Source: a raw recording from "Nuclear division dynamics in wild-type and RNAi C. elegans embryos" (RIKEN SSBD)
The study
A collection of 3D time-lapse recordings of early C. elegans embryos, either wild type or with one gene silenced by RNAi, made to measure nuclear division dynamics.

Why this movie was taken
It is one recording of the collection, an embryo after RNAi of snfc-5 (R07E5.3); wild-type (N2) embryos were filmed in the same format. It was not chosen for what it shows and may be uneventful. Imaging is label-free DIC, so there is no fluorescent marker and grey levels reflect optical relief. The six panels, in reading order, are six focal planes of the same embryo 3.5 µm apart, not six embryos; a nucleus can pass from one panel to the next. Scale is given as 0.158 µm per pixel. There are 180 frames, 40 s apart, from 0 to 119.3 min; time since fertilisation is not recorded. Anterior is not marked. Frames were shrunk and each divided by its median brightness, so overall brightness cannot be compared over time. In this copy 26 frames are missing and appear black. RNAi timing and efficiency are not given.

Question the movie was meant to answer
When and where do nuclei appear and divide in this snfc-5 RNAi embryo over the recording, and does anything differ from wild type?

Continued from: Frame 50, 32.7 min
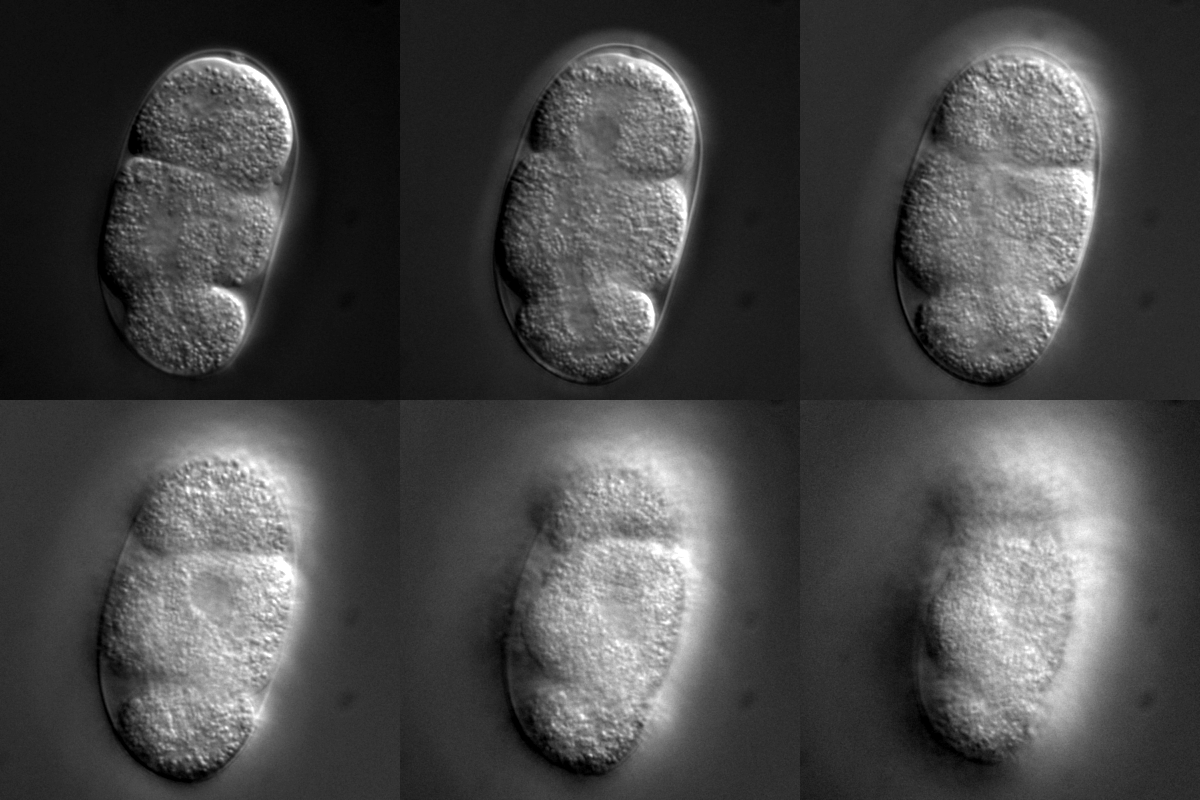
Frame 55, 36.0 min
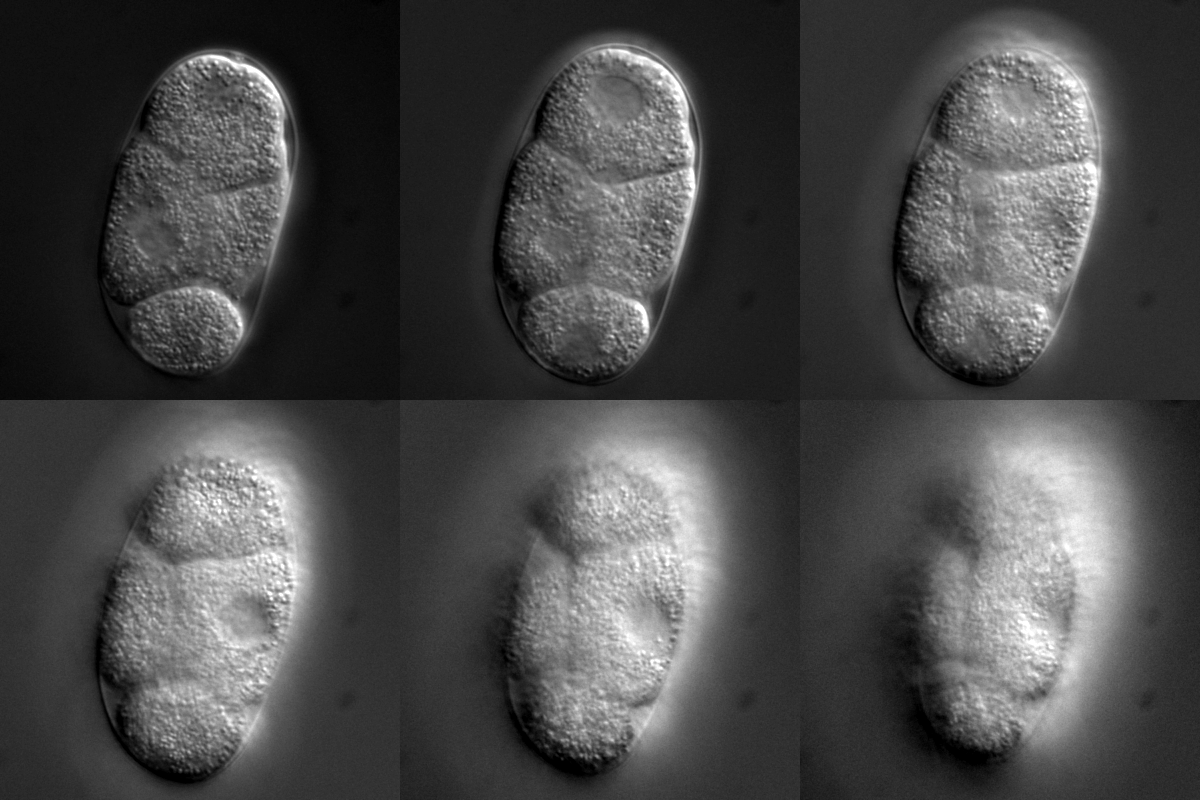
The embryo has finished its second round of division and now has four cells: ABa, ABp, EMS and P2. P1's neck is sealed by 34.0 min in the upper plane, where a continuous boundary separates P2 from larger EMS. P2's anterior face is peaked at first, then domes by 36.0 min, probably as tension evens out after cytokinesis.

Nuclear re-formation follows the same order as division. ABa and ABp already have large, distinct nuclei, while EMS and P2 show only softer clearings by 36.0 min, so their nuclei are probably still re-forming. ABa's nucleus moves toward its anterior cortex, and ABp's moves to its outer flank and posteriorly, perhaps carried by centrosome-linked microtubules.

ABa's posterior face folds to a point where EMS and ABp meet, and an EMS–ABp boundary becomes visible. These cells lie side by side as well as at different depths, confirming that the dorsoventral axis is oblique. ABp reaches P2 in deeper planes, the contact used for Notch signalling in wild type. No snfc-5 defect is evident.

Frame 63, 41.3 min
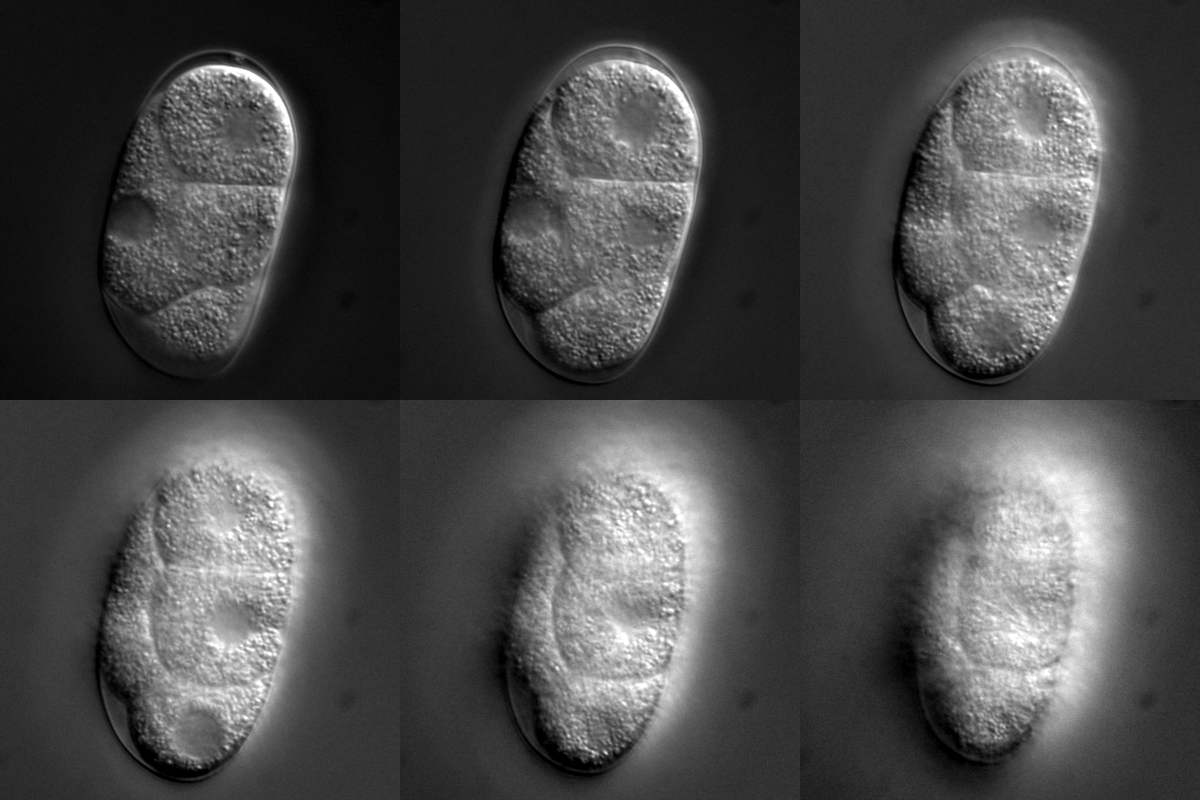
The embryo is preparing its next divisions while its four cells slide into a tighter packing. EMS and P2 finish rebuilding sharp nuclei by 38.0–38.7 min, confirming the soft clearings at 36.0 min. ABa and ABp run ahead: their large nuclei are crisp through 39.3 min, but by 41.3 min ABp's is irregular and ABa's edge is softer, while those of EMS and P2 stay distinct. The AB daughters are probably nearing or starting envelope breakdown together, about 14 min after AB's, though nuclei shifting between planes could mimic this.

ABa's posterior apex moves toward the EMS side, then EMS spreads anteriorly along ABa's flank, mostly after 39.3 min. ABa draws back from the anterior shell, ABp's boundary with EMS curves, and P2 shifts to ABp's side, opening a space beside EMS. Adhesion and unequal cortical tension inside the shell probably drive this, perhaps with AB-cell mitotic rounding. EMS now lies clearly opposite ABp, so more of the dorsoventral axis is in plane. No snfc-5 defect is evident.

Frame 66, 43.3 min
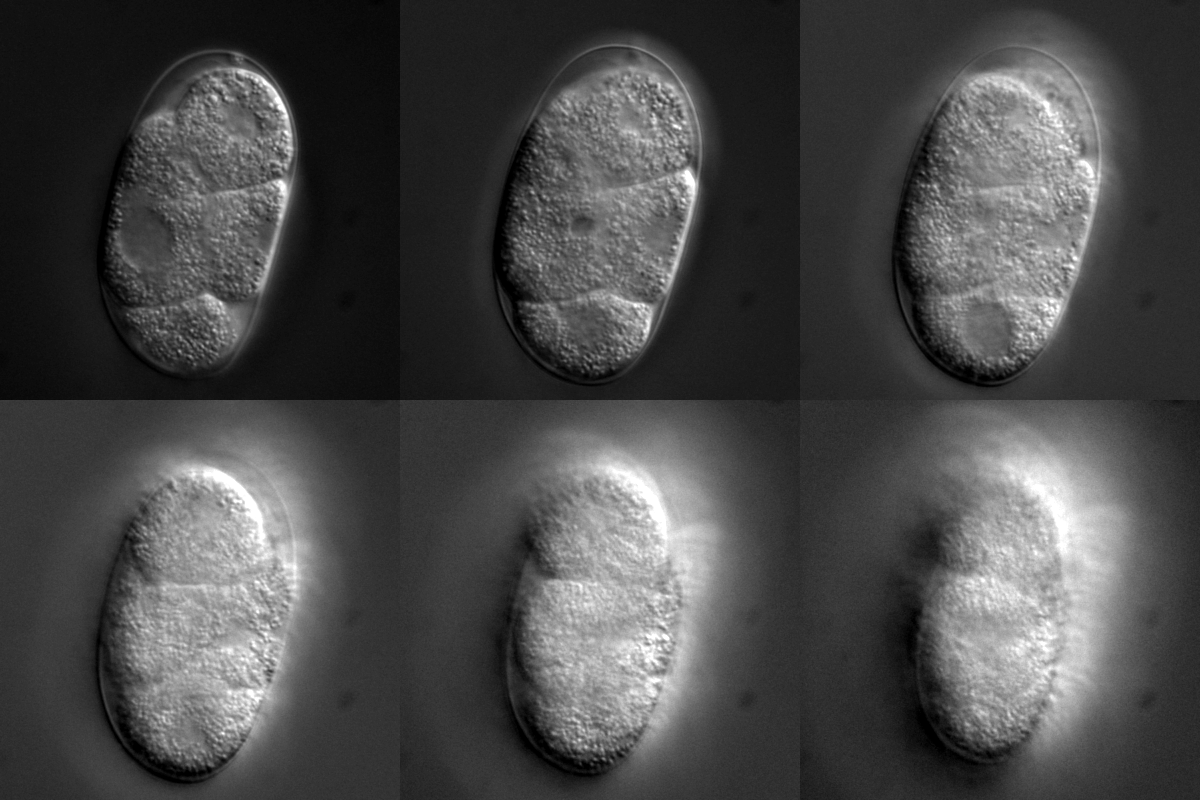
The four cells roll together about the long axis inside the shell as ABa and ABp go further into mitosis. Little moves up to 42.0 min; the next recorded moment, 43.3 min, shows a new packing. EMS's nucleus has shifted inward from the flank in the upper planes, and ABp spans most of the embryo's width in deeper ones. P2's nucleus also rises by about one plane, 3.5 µm. The shell stays put, so the cells moved within it. Their dorsoventral axis therefore now runs more through the stack, reversing the trend noted at 41.3 min.

ABa draws back from the anterior shell and a cleft opens where it meets ABp at the outer flank, consistent with mitotic rounding. A dent beside ABa's anterior shoulder in the shallowest plane may be the start of its furrow. Stiffening or elongating AB cells could have tipped the packing into a new stable position, but that is a guess.

ABa keeps only soft, irregular clearings and ABp's former nucleus is no longer distinct, which favours envelope breakdown, though the roll complicates this. EMS and P2 keep crisp nuclei, so the AB lineage still leads. No completed cleavage or clear snfc-5 defect is visible.

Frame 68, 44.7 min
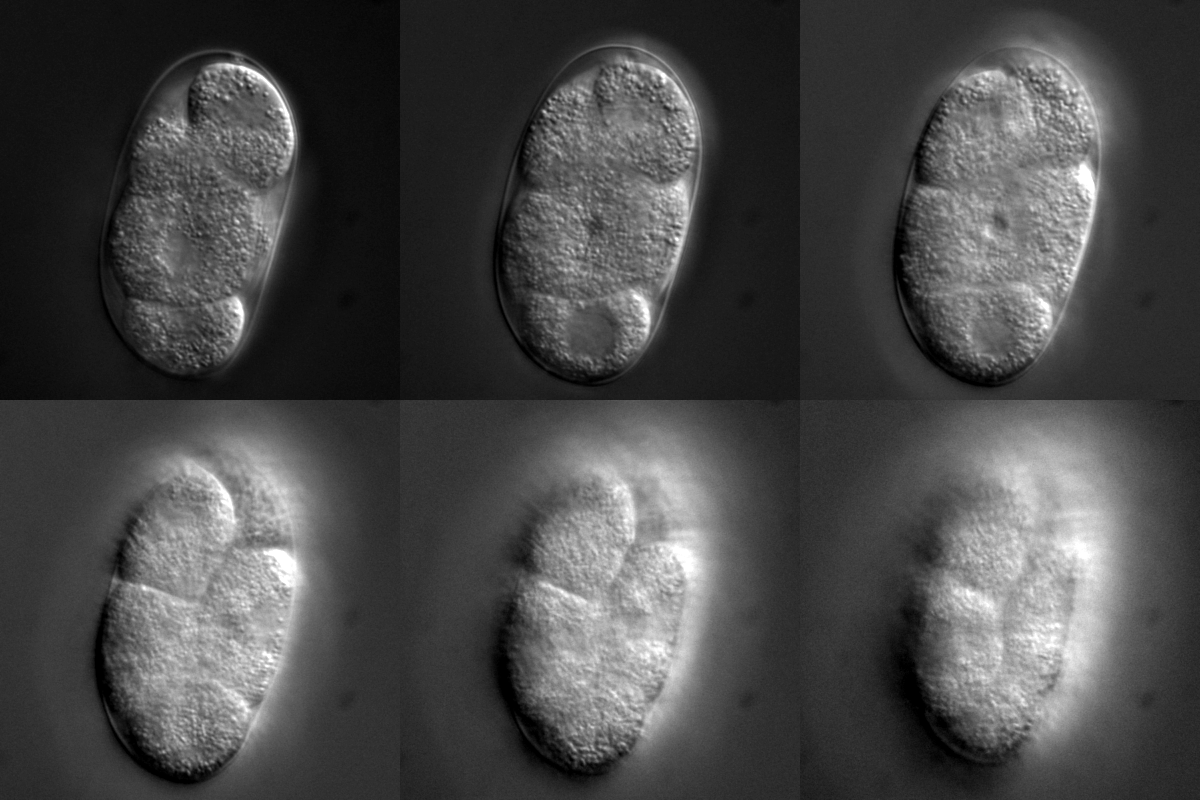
ABa is now cleaving, and ABp is probably beginning cytokinesis too. ABa's anterior surface folds inward between 43.3 and 44.7 min, leaving one lobe in the shallow planes on one flank and another reaching deep on the opposite flank. The spindle was therefore probably oblique through the stack. A pale clearing lies beside this cleft in a middle plane, perhaps the spindle midzone, so complete separation is not established.

In the deepest planes a groove appears at 44.0 min and sharpens by 44.7 min, probably dividing ABp into left and right lobes, though a shifted boundary with a neighbour could look similar. The near synchrony and transverse splitting resemble wild type, where AB daughters divide roughly left-right.

The roll continues, moving EMS's softer clearing toward mid-width and P2's nucleus another plane shallower, about 7 µm in all since 42.0 min. P2 remains in interphase or prophase; EMS's state is uncertain.

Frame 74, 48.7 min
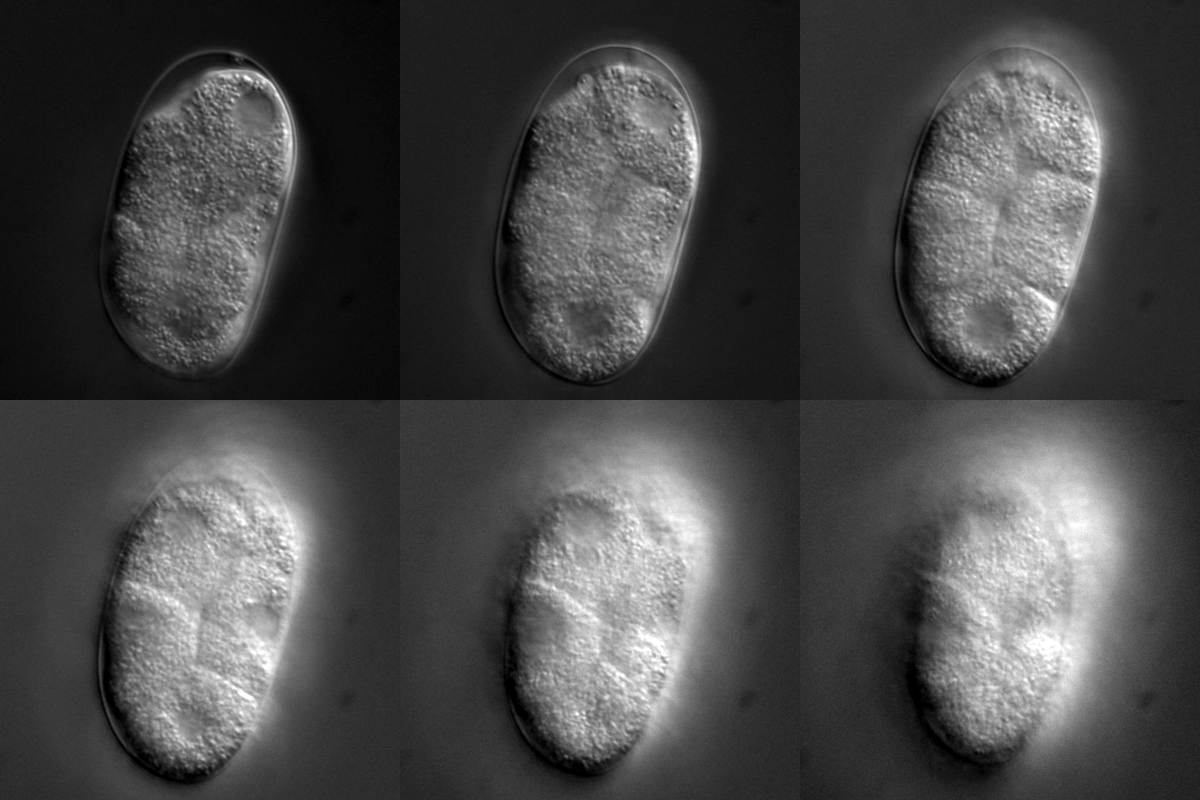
The AB daughters complete their divisions and rebuild nuclei while EMS enters mitosis, so the embryo now has six cells. In the deeper planes the groove suspected at 44.7 min becomes a continuous midline boundary by 46.0 min and reaches shallower planes by 48.7 min, confirming that ABp was dividing into left and right cells. Round clearings sharpen in both ABa daughters, one shallow on one flank and one deep on the other, supporting the oblique spindle. These cells also spread into the anterior clefts, probably as mitotic cortical tension falls and adhesion flattens their contacts.

EMS still shows a nucleus at 46.0 min but loses it by 46.7–47.3 min, probably through envelope breakdown, a few minutes after the AB daughters. Paired notches on its flanks at 48.7 min may be its furrow, which would separate anterior MS from posterior E, though spreading neighbours could mimic this. P2 keeps its nucleus, preserving the wild-type order; no snfc-5 defect is evident.

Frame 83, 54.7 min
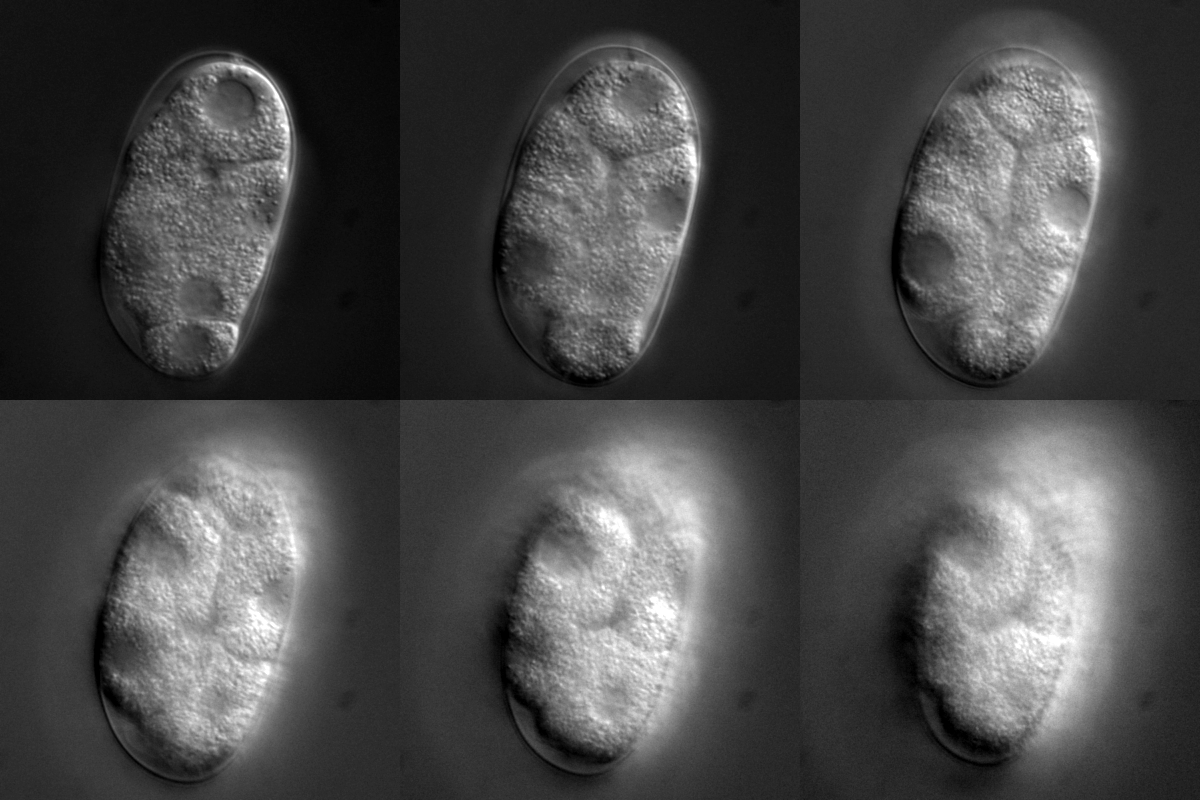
EMS has completed its division into anterior MS and posterior E, and P2 has divided too, bringing the embryo to about eight cells. The notches suspected at 48.7 min become a continuous MS–E boundary by 50.7–52.0 min, confirming the furrow. E's nucleus re-forms beside P2's progeny and is crisp by 53.3 min; MS's is not clear and may lie nearer the surface than the shallowest plane.

P2 pulls off the posterior shell, probably through mitotic rounding, and its nuclear edge blurs by 50.7 min, about four minutes after EMS lost its nucleus, as in wild type. By 51.3 min a small lobe is pinching off at the posterior tip, and by 52.0 min a continuous boundary separates it from E in the shallowest plane. This is probably P3; a clearing in deeper planes is probably the C end of the division. By 54.7 min the small cell shows a soft new clearing. Its boundary with C, running through the stack, is not resolved.

ABp's daughters now show large nuclei on opposite flanks, one farther anterior. The shallow ABa daughter spreads over the anterior tip as the deep one shifts posteriorly. This resembles the wild-type left-right skew, but handedness depends on the unverified stack direction. No snfc-5 defect is evident.

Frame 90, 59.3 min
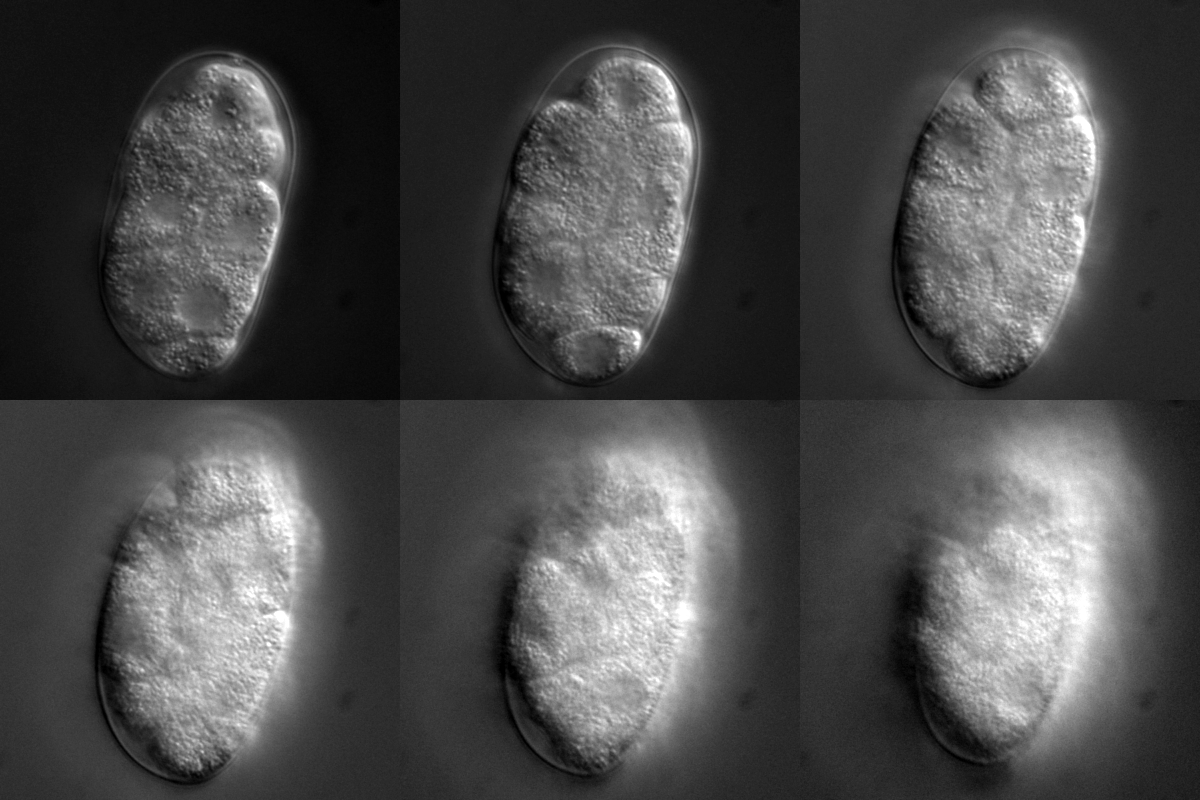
The four AB granddaughters pass through mitosis nearly together and are now cleaving, taking the embryo from eight cells toward twelve. Their large nuclei are sharp through 55.3 min, become irregular by 57.3 min and are mostly lost by 58.0–58.7 min, so envelope breakdown probably fell around 55.5–58 min. The cells then round and draw off the shell. By 59.3 min clefts isolate a lobe at the anterior tip and notch one flank, roughly 14–15 min after ABa cleaved. Some new soft clearings in the mid-embryo are probably spindle-pole regions or re-forming AB nuclei; the shallow one just ahead of E may instead be MS's nucleus coming into view. Separation is not established for every cell, and the deep ABa daughter is hard to follow.

The small posterior cell, presumably P3, now has a distinct outline and nucleus in the shallow planes, and a deep clearing, probably C's nucleus, persists. E keeps its enlarging nucleus, still in interphase or prophase. AB synchrony ahead of E resembles wild type, with no evident snfc-5 defect.

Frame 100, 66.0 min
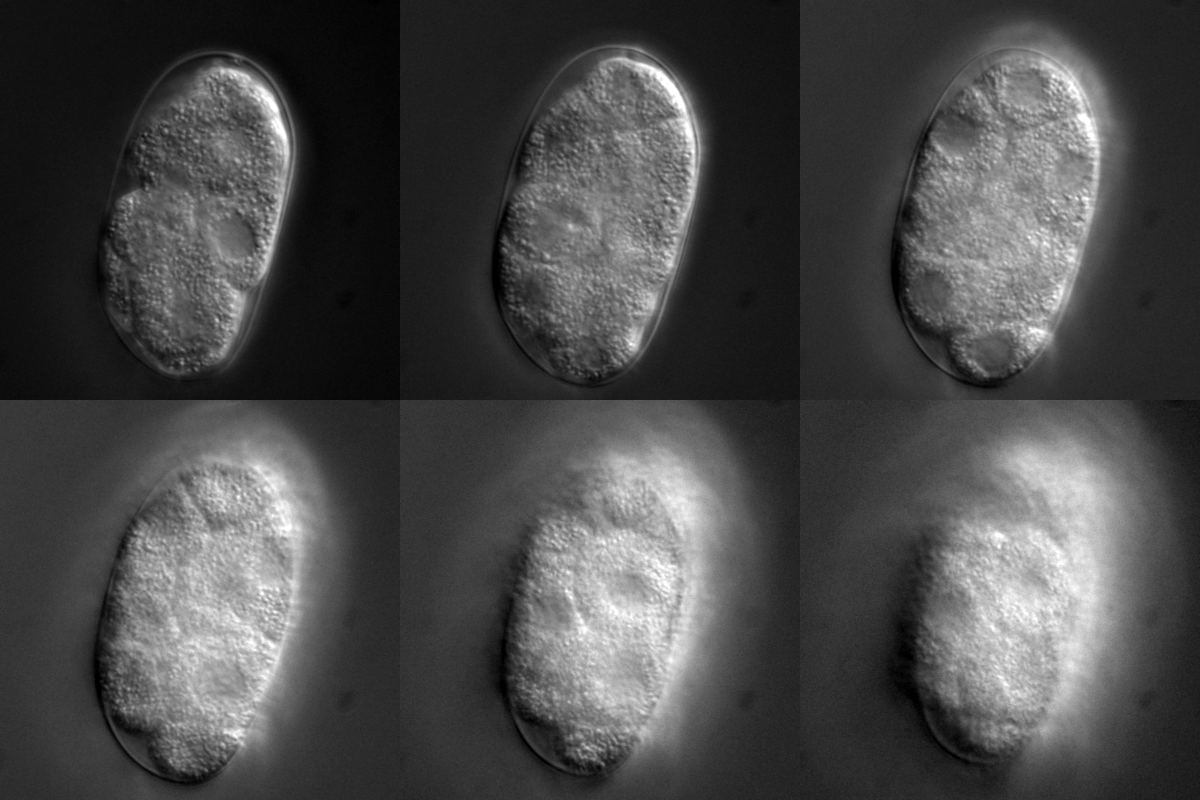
The AB lineage finishes its third round of division while MS and E enter mitosis, so the embryo is probably at or just past 12 cells. Small nuclei sharpen in the AB daughters from 62.6 min, three of them around the anterior end in a middle plane, and a midline boundary separates nuclei on opposite sides deeper down. Not every AB daughter can be counted. These cells also fill the anterior clefts, probably as mitotic tension falls.

The large shallow clearing ahead of E enlarges by 62.6 min and is probably MS's nucleus. It turns irregular by 64.6 min, when E's also elongates; both are diffuse by 66.0 min. Envelope breakdown is therefore likely. A flank notch beside MS may reflect rounding or an early furrow.

P3 keeps a crisp nucleus; C's becomes less distinct. Several nuclei appear one plane deeper, so focus drift may contribute. The AB, then MS/E, then P3 order resembles wild type.

